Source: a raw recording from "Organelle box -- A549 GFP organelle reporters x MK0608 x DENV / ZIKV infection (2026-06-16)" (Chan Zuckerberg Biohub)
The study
Live A549 human lung adenocarcinoma cells carrying a GFP organelle marker and an mCherry virus reporter are imaged with or without dengue or Zika infection, in MK-0608 (an inhibitor of viral genome replication) or its solvent DMSO.

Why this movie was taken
It is one of 9 fields of well A4, uninfected with DMSO, the control for drug-treated and Zika-infected wells filmed with this marker. Fields may overlap and are not independent replicates; none was chosen for what it shows. Top left: GFP-SEC61B (endoplasmic reticulum), maximum projection that may miss part of the cells' depth. Top right: label-free phase, one plane. Bottom left: mCherry pAL17, a Zika translocation sensor; from general knowledge, not the record, such sensors are anchored in the endoplasmic reticulum and enter the nucleus once cut by viral protease. Bottom right: merge, GFP green, mCherry magenta. Spinning-disk confocal, 0.353 µm per pixel. Four frames: 0, 6, 12, 18 h after the first. Cells can move, divide or detach unseen between frames. Contrast is fixed, gamma 0.7; bright parts can saturate. Bleaching, drift and focus are uncorrected.

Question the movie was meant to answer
Without virus or drug, how do the cells, the endoplasmic reticulum marker and the sensor look, and does anything change over 18 h?

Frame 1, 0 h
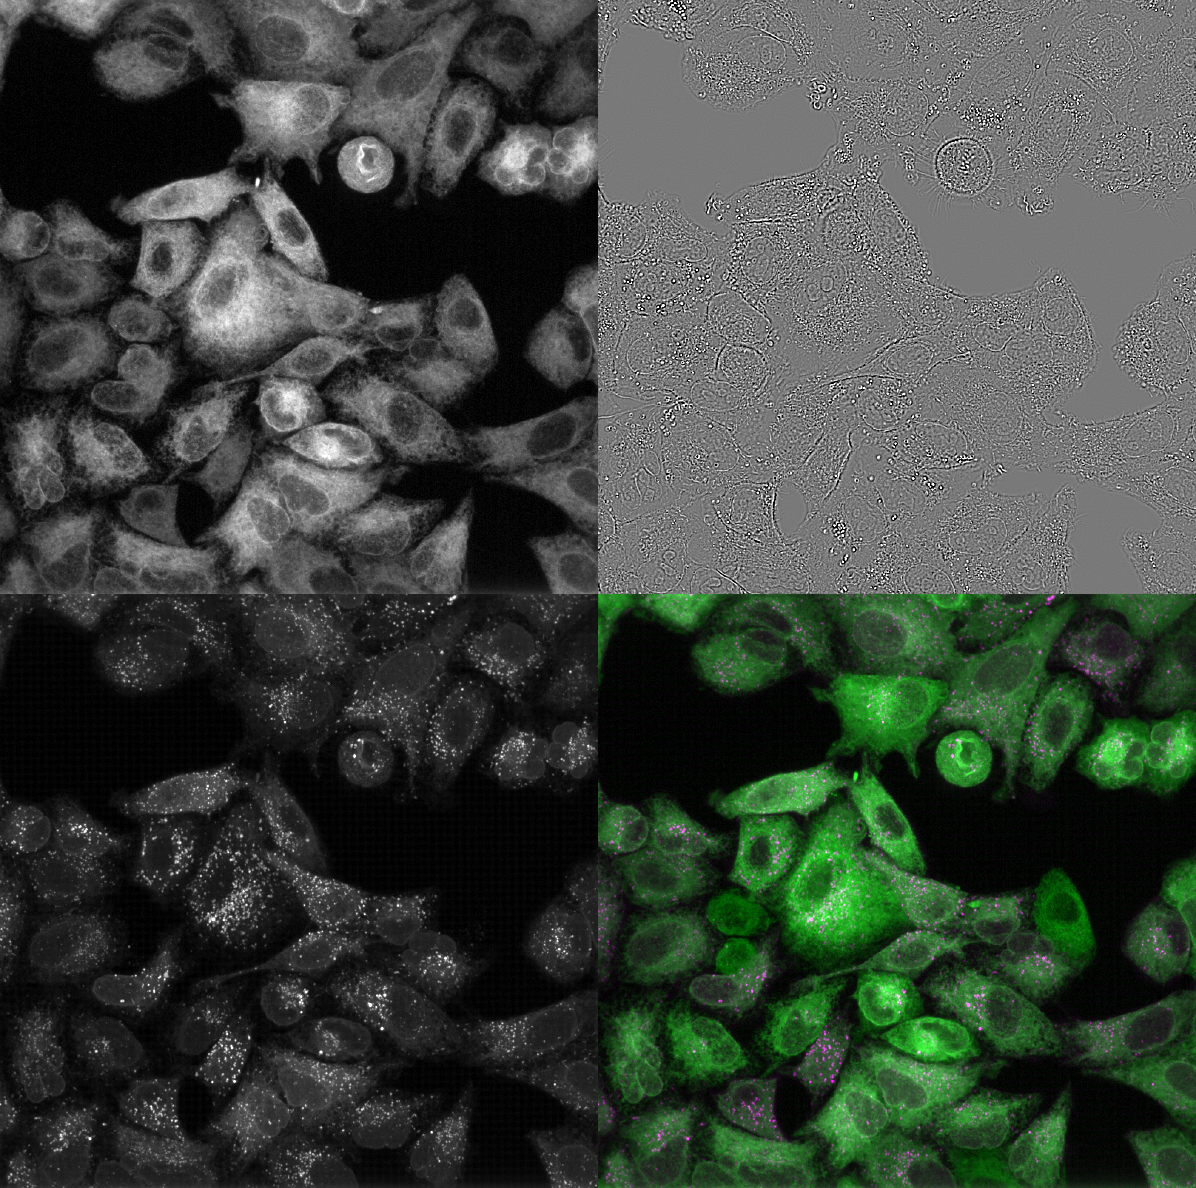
These A549 lung epithelial cells carry two reporters tied to the endoplasmic reticulum (ER). SEC61B belongs to the translocon, the channel through which new proteins enter the ER, so its GFP fusion marks ER sheets, tubules and the continuous nuclear envelope. The sensor should stay on ER membranes until viral protease cuts it and its mCherry part moves to the nucleus, as in a published ER-anchored flavivirus reporter [PMC9640912]. With neither virus nor drug, this well shows how much sensor redistribution, ER change and growth occurs without them.

The cells form a patchy, subconfluent sheet, with about a quarter of the ground open. GFP-SEC61B is dense around nuclei, thins to a lacy periphery and rims darker nuclei, some of them lobed, as expected of an intact ER. Its level varies between cells. One rounded cell beside a gap is probably in mitosis: folded ER borders an irregular ER-poor core, as condensed chromosomes would leave, and thin fibres tether it to the ground. Such fibres also form when interphase cells round up on losing adhesion [PMC10165398], so detachment is not excluded.

The sensor gives a faint cytoplasmic and nuclear-rim signal plus many bright puncta, often gathered beside the nucleus, as in one large central cell, and no nucleus stands out as strongly filled. The puncta are probably lysosomes holding acid-resistant mCherry, or sensor aggregates; no marker here distinguishes these. A few GFP-positive cells, including a wedge-shaped one at a gap edge, have almost no sensor, so they could not report cleavage.

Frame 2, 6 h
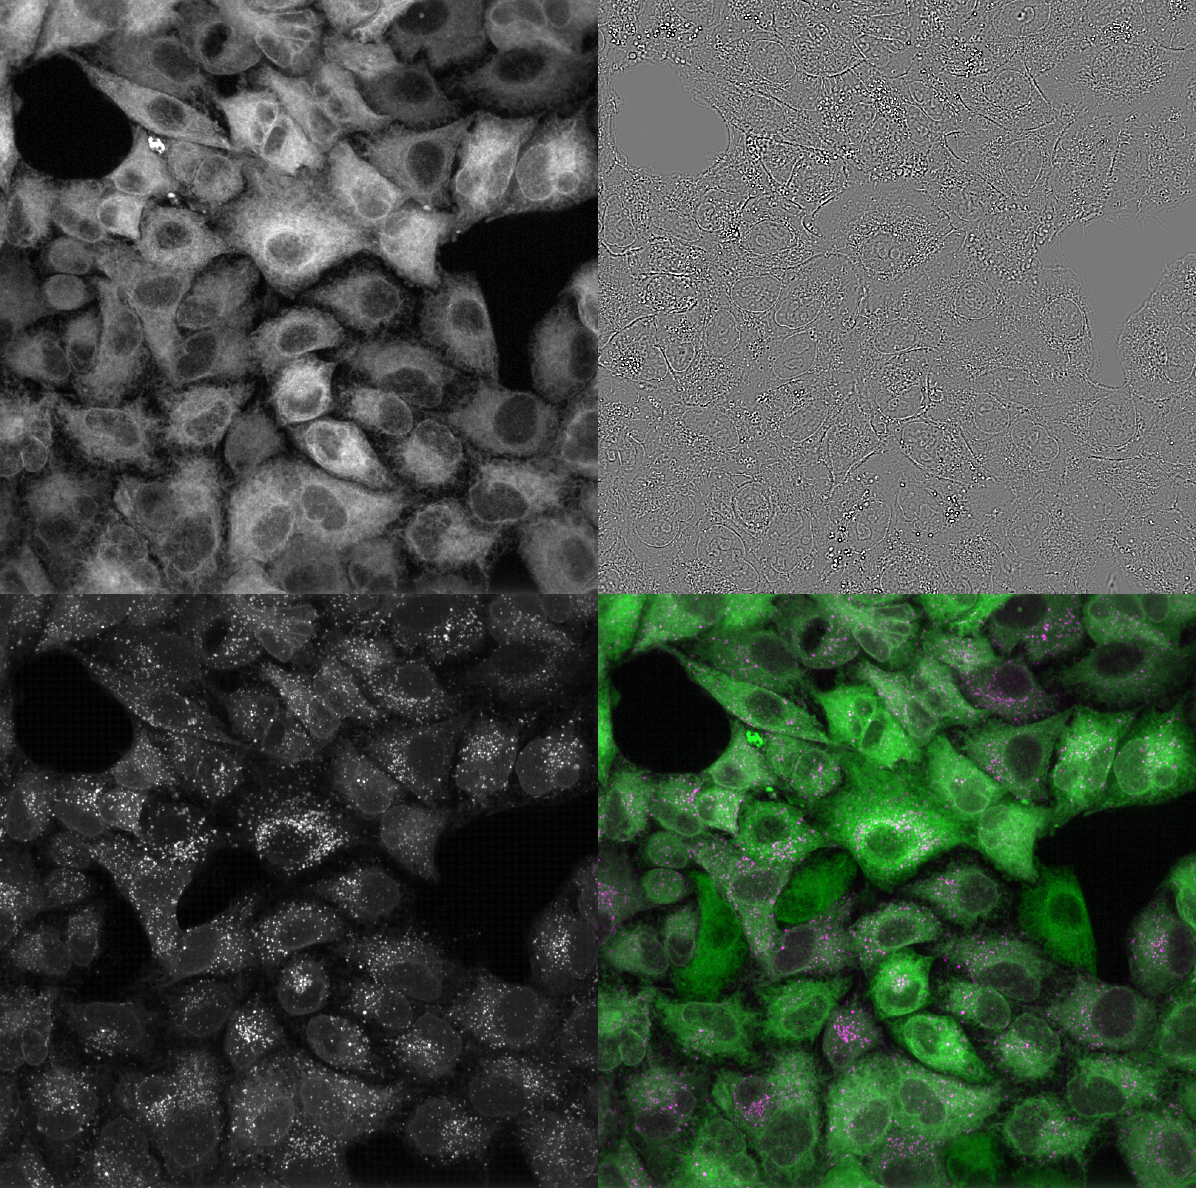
The uninfected sheet is closing its open ground: cells have spread and moved into the space that divided the sheet, cutting bare area from about a quarter to under a tenth of the field. A smooth-edged round hole remains, with a somewhat larger gap beside the wedge-shaped cell. Crawling and spreading, with growth and arrivals from outside the field, probably all contribute; six-hour sampling cannot apportion them.

Lack of sensor makes a few cells traceable. Two small, compact sensor-negative neighbours have probably become the two larger, elongated sensor-negative cells now lying apart nearby, which would fit sisters spreading after a recent division. The rounded cell is gone from its place, and two flattened cells with similar GFP near there are probably its daughters, though detachment remains possible. Another cell has partly rounded up and lost its nuclear rim around an oval core free of both reporters, with fibres at its edge, so it is probably in mitosis. A compact SEC61B-bright clump near the round hole, coarsely granular in phase, is probably debris from a dying cell.

Elsewhere GFP-SEC61B still shows nuclear rims and lacy peripheral ER. The sensor remains punctate; in what is probably the same large central cell the puncta hug the nucleus but still lie mostly on one side, and no nucleus has clearly filled. Crowding and spreading alone therefore produce no obvious false translocation so far.

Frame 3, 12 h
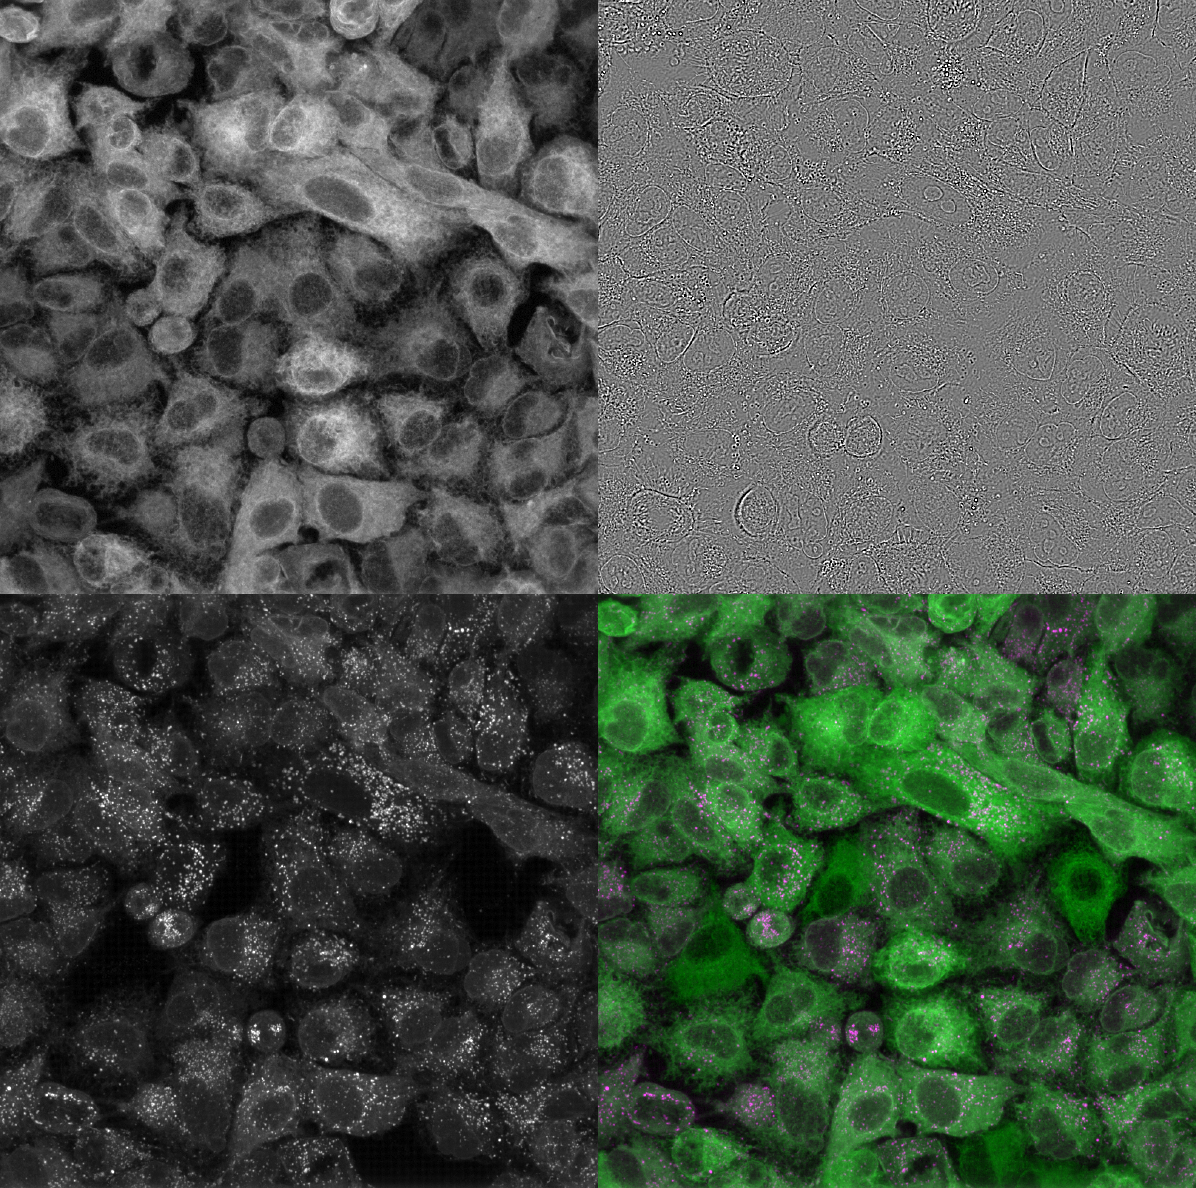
The uninfected sheet has become nearly confluent while still dividing: cells now cover both the round hole and the larger gap, leaving only small clefts, about 1% of the field. Spreading clearly contributes, since long, stretched cells span former open ground, though division and immigration may add cells. The four sensor-negative cells remain near their earlier places. The wedge-shaped one has a rounder outline but about the same spread area and an intact nucleus, and still borders a narrow cleft, so neighbours have reshaped it without clearly compacting it.

Several cells are probably in or near mitosis. One rounded cell beside a cleft has ER and sensor crowded around a central bar, roughly 8 by 13 µm, that excludes both, with no nuclear rim, as a metaphase chromosome plate would. A round cell with little SEC61B holds its sensor puncta in two clusters and, in phase, abuts a second round body of similar size. They may be new sisters of the flattened, puncta-rich cell seen nearby at 6 h. A small, unequal round pair could be dividing or dying.

The probable large central cell has elongated. Its puncta still lie mainly to one side of the nucleus, as they did at 0 and 6 h, so this polarity did not arise with the elongation. Nuclear rims and lacy ER persist in spread cells, and no nucleus has clearly filled with sensor, so near-confluence has not mimicked cleavage.

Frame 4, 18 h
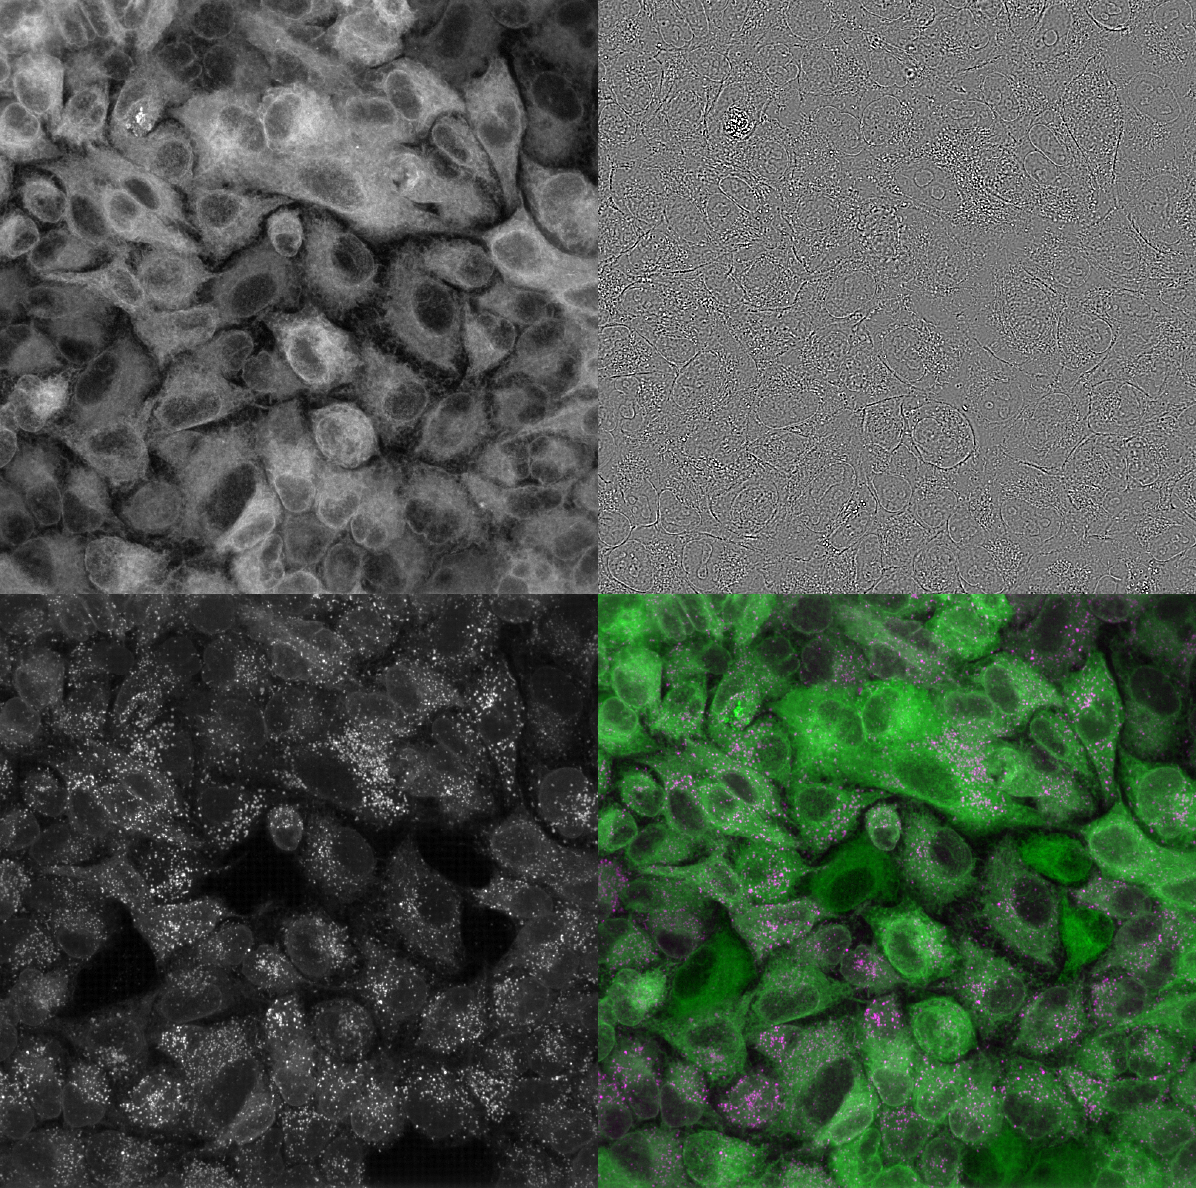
The uninfected sheet keeps proliferating as it packs together, and its last clefts have closed. The wedge-shaped sensor-negative cell has probably divided: where one of about 610 µm² stood at 12 h, two of nearly equal size, about 340 µm² each, now lie close together. Lack of sensor passing to both daughters would explain this.

The round cell with two puncta clusters has gone, and two puncta-rich cells lie nearby, supporting division. The unequal round pair has also gone, but spreading and detachment remain indistinguishable. A SEC61B-bright cell that was spread at 12 h has rounded with its nucleus still outlined, perhaps approaching mitosis. Elsewhere, a GFP-bright clump coincides with a granular body in phase beside an intact rimmed nucleus. It is probably debris from a dying cell lying on or taken up by a neighbour, and resembles the clump seen at 6 h, so some loss may accompany growth.

Most cells keep nuclear rims and reticular ER, and the sensor stays punctate without clear nuclear filling. Diffuse sensor signal over cell-covered ground has risen about 30% since 0 h, more than SEC61B at about 16%, which may reflect sensor accumulation or thicker, crowded cells; bleaching evidently did not outweigh it. At these four times, growth, crowding and probable division thus produced no obvious false translocation.

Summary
In these uninfected A549 cells, SEC61B marks the ER and nuclear envelope, while the sensor should stay on ER membranes unless viral protease cuts it. At 0 h the cells formed a patchy sheet with about a quarter of the ground open. By 6 h bare ground was under a tenth, in a round hole and a larger gap. By 12 h only small clefts remained, and by 18 h the sheet was tightly packed.

Spreading visibly contributed, and division probably added cells. Rounded cells with ER arranged around a central core were present at 0, 6 and 12 h, as in mitosis. The wedge-shaped sensor-negative cell of 0–12 h was replaced by two equal sensor-negative cells at 18 h, and a rounded cell with two puncta clusters at 12 h was followed by two puncta-rich cells. Granular, GFP-bright bodies at 6 and 18 h suggest occasional death. Through this remodelling most cells kept nuclear rims and reticular ER, and the sensor remained as puncta over a faint cytoplasmic and nuclear-rim signal.

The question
The movie answers this largely for appearance, only partly for cause. Without virus or drug, cell density, shape and neighbours change substantially, most clearly between 0 and 12 h. Across all four frames, ER organisation shows no sustained, field-wide change, and the sensor stays punctate with no clearly filled nucleus. Sensor signal over cells does drift upward, by about 30%, against 16% for SEC61B. In a Zika-infected DMSO field filmed with the same markers, many nuclei had filled with sensor by 12 h and dense ER masses had formed beside nuclei; neither is seen here. Puncta, rounded cells, lobed nuclei and cell-to-cell differences in reporter level are therefore background features, not by themselves signs of infection.

Six-hour gaps could hide brief events, and projection and uncorrected bleaching limit judgements of weak nuclear signal or intensity trends. One field cannot give a false-positive rate or show DMSO's own effect.

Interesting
1. Sensor loss appears heritable. Negative cells persist throughout, and the wedge-shaped one probably produced two negative cells by 18 h. Silencing or loss of the transgene could explain this, and such cells would be missed as infected. I am confident of persistence, fairly confident of lineage. Test: frequent imaging, sorting and regrowth, then transgene PCR and mRNA measurement.

2. The sensor is strongly punctate without virus. Puncta could be lysosomes holding mCherry from normal turnover or ER-phagy, or aggregates. The pattern is certain, its identity unknown. Test: LAMP1 and LysoTracker co-imaging, lysosomal and autophagy inhibition, and blots for mCherry fragments.

3. Sensor signal rose in this field and, by about 23 to 27%, in another field of this well and in an uninfected MK-0608 field that began about 90% covered. Closing gaps therefore cannot be the whole cause; slow sensor accumulation or taller cells could be. Confidence is good for the rise, low for its cause. Test: a volume dye, three-dimensional stacks and a cycloheximide chase, so that nuclear signal is always scored against cytoplasm.

